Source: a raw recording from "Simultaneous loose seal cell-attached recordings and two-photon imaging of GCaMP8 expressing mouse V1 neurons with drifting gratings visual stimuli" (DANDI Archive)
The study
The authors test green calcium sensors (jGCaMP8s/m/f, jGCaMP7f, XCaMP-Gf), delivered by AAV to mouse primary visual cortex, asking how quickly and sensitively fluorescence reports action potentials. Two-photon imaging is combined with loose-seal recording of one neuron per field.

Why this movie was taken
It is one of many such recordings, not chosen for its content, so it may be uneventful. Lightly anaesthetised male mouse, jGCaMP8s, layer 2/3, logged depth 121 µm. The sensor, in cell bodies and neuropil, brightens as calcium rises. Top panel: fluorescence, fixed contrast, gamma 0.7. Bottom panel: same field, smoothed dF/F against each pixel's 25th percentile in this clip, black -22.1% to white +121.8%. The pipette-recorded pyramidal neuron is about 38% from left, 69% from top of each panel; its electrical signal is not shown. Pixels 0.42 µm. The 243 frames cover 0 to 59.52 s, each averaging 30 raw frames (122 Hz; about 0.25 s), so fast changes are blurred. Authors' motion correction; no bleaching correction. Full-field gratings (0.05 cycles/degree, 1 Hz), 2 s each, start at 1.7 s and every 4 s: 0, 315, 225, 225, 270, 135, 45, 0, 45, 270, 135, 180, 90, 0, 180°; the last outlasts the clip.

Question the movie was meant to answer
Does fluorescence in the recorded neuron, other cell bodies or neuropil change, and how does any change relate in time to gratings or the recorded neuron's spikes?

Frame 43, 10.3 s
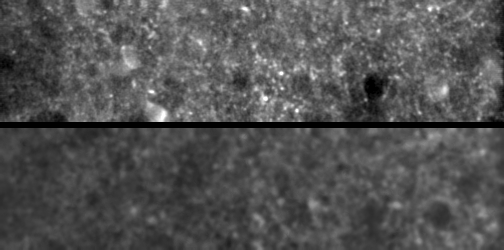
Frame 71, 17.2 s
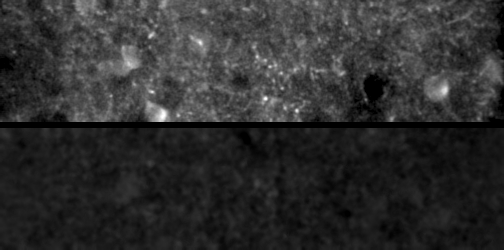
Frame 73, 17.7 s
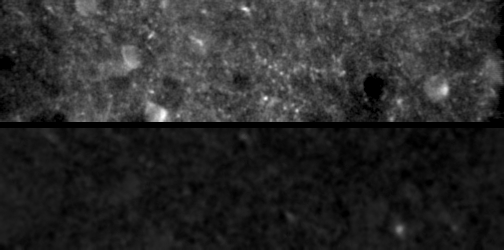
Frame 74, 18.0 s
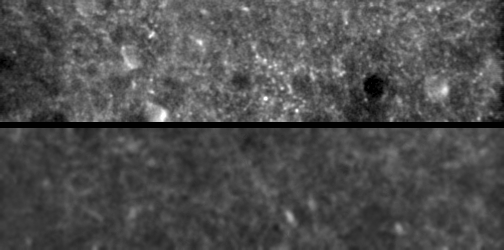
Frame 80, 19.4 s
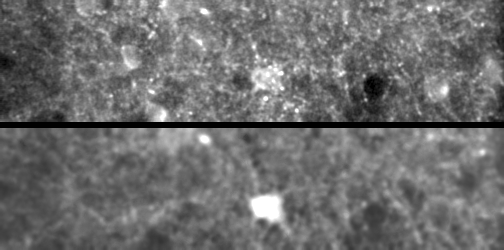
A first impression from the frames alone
Neuropil rebounds repeatedly about 0.3 to 0.9 s after grating offset, even after the grating that evoked no onset response. Seen: the notes treat the blank bouts one at a time, but listed together they cluster. Rises or peaks at 8.1, 12.5, 16.5, 24.1, 28.3, 32.2, 40.6, 44.0 and 48.5 s fall about 0.3 to 0.9 s after the preceding offset (7.7, 11.7, 15.7, 23.7, 27.7, 31.7, 39.7, 43.7, 47.7 s). That is nine of the 14 offsets in the clip. The 8.1 s pulse follows the 315° grating, which had no onset rise, and the 16.5 s pulse was called hard to tie to a stimulus. Inference: this could be a true OFF input, or a slow oscillation whose phase is reset by onset and rings on into the blank. Some rises (for example 12.5 s) begin almost at offset, and the clustering was spotted after the fact.

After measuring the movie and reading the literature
Small brain glow often follows grating disappearance
In one recording of a lightly anaesthetised mouse's visual cortex, a small field-wide calcium bump came within a second of a striped pattern disappearing on 8 to 13 of 14 occasions, depending on how small a bump is counted, but none of five other recordings clearly showed it, and its cause is untested.

Neuropil calcium in visual cortex reflects pooled activity of axons and dendrites. The first reader saw it swell again shortly after gratings disappeared, and proposed an OFF input or an onset-reset oscillation. The test that would decide, varying grating duration, cannot be run: every grating lasts two seconds. The cause is therefore untested.

Several results go against a rebound. The offset-aligned mean never rises: it stays near 24% for half a second, then falls. Rises of similar size start from other moments in the cycle. None of five other movies repeats the effect after correction for window choice; the other recording of this mouse simply decays. Eighteen weak-onset trials from six movies show no later bump. Offset terms worsen prediction in four of six movies.

What remains is timing in one clip. Peaks fall 0.2-1.0 s after offset on 13, 11 or 8 of 14 trials, depending on threshold. A null of smooth, non-rebounding response plus shifted residual fluctuations gives 8.0, 6.6 and 4.6. Letting the window lie anywhere, the excess remains at the two looser thresholds (P<1/600 and 0.008) but not the strictest (0.053). All nine bumps the reader listed are among the 13. The single grating without an onset response, 315°, was indeed followed by a rise of 0.10 dF/F.

The bumps themselves are tissue fluorescence: shift is at most 0.1 pixel and a dark vessel hole changes about a fifth as much as the field. Averaging over 0.25 s blurs them but cannot lock them to offset; the choice of this minute could have been favourable.

I slightly favour a weak, variable OFF-type response over spontaneous slow-wave-like events riding on a prolonged response. The rival is nearly as good: post-offset rises (n=8) are spatially flat like late-blank rises (n=3) and unlike onset rises (n=10), and other recordings show a weak pooled trend only, 29 of 70 against 23.4±3.5 (P=0.07). A reset oscillation is less likely, since residual fluctuations show no one-second rhythm and bumps do not follow the previous peak, but it is not excluded. The slow fall, 1.1 s to half, suggests activity outlasting the grating, since the sensor's half-decay in flies is 198 ms.

The source passages read do not report this. The nearest paper opened, PMC5519560, describes coherent neuropil grating responses in lightly anaesthetised mouse V1 and a prolonged calcium time course under anaesthesia; PMC4537103 refers to the well-known OFF response. Only the offset clustering in this clip is left, an ordinary kind of event, modestly supported.

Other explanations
1. Spontaneous slow-wave-like events on a prolonged response (about 40%). For: bumps of similar size inside gratings and late in blanks (25.1, 45.0 s); post-offset rises are spatially flat (left-right gradient 0.05±0.19, n=8) like late-blank rises (0.05±0.37, n=3) and unlike onset rises (0.60±0.05, n=10); explains the flat mean and poor replication. Against: the locked excess in this clip.
2. Onset-reset oscillation (about 10%). Against: residual autocorrelation decays from 0.76 to about 0 by 1.75 s with no 1 s peak; the 315° case; no link to the preceding peak. Not excluded, since duration never varied.
3. Sensor decay alone (<3%): cannot make rises; jGCaMP8s half-decay in the fly assay is 198 ms.
4. Motion, light leak, display or processing (<2%). The traces are from the fluorescence panel, so dF/F scaling cannot create them. Averaging 30 raw frames blurs peaks by about 0.25 s but cannot lock bumps to offset. The clip is 7,290 of 19,520 raw frames; excerpting could have picked a favourable minute, and the rest was unavailable.

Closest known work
Nearest, PMC5519560 (opened): L2/3 neuropil responses to gratings in lightly anaesthetised mouse V1, coherent across the field, with a calcium time course described as more prolonged under anaesthesia. Same: preparation type, prolonged coherent neuropil. Differs: 0.6 s gratings; no offset rebound in passages read. What is left here is only the offset clustering in one clip.
PMC4537103 (opened): awake V1 late reactivation 0.4-2 s after a grating flash of 50 ms or less; no evident long-delayed LFP activity above 200 ms; refers to a "well-known OFF response".
PMC9722264 (opened): visually evoked slow calcium waves with a refractory period of about 2 s, deeper isoflurane; supports rival 1.
PMC11039481 (opened): V1 gratings; no grating-offset result in passages read.
PMC4338011 (opened): isoflurane raises spontaneous correlations (abstract); no offset analysis in passages read.
PMC5547194 (opened): only unrelated passages returned.

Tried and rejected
Trial-averaged rebound: none. Rise size versus other cycle phases: not larger. Weak-onset trials pooled across six movies: no bump. Deconvolved drive: stays up to about +0.5 s, then drops; no peak beyond a 1-2% wobble. Offset terms in the predictive model: worse in 4 of 6 movies. Scan-corrected clustering at the strictest threshold: P=0.053, with a later best window. Not runnable: variable grating duration, full-rate data, grating-free control, direction tuning (too few repeats).

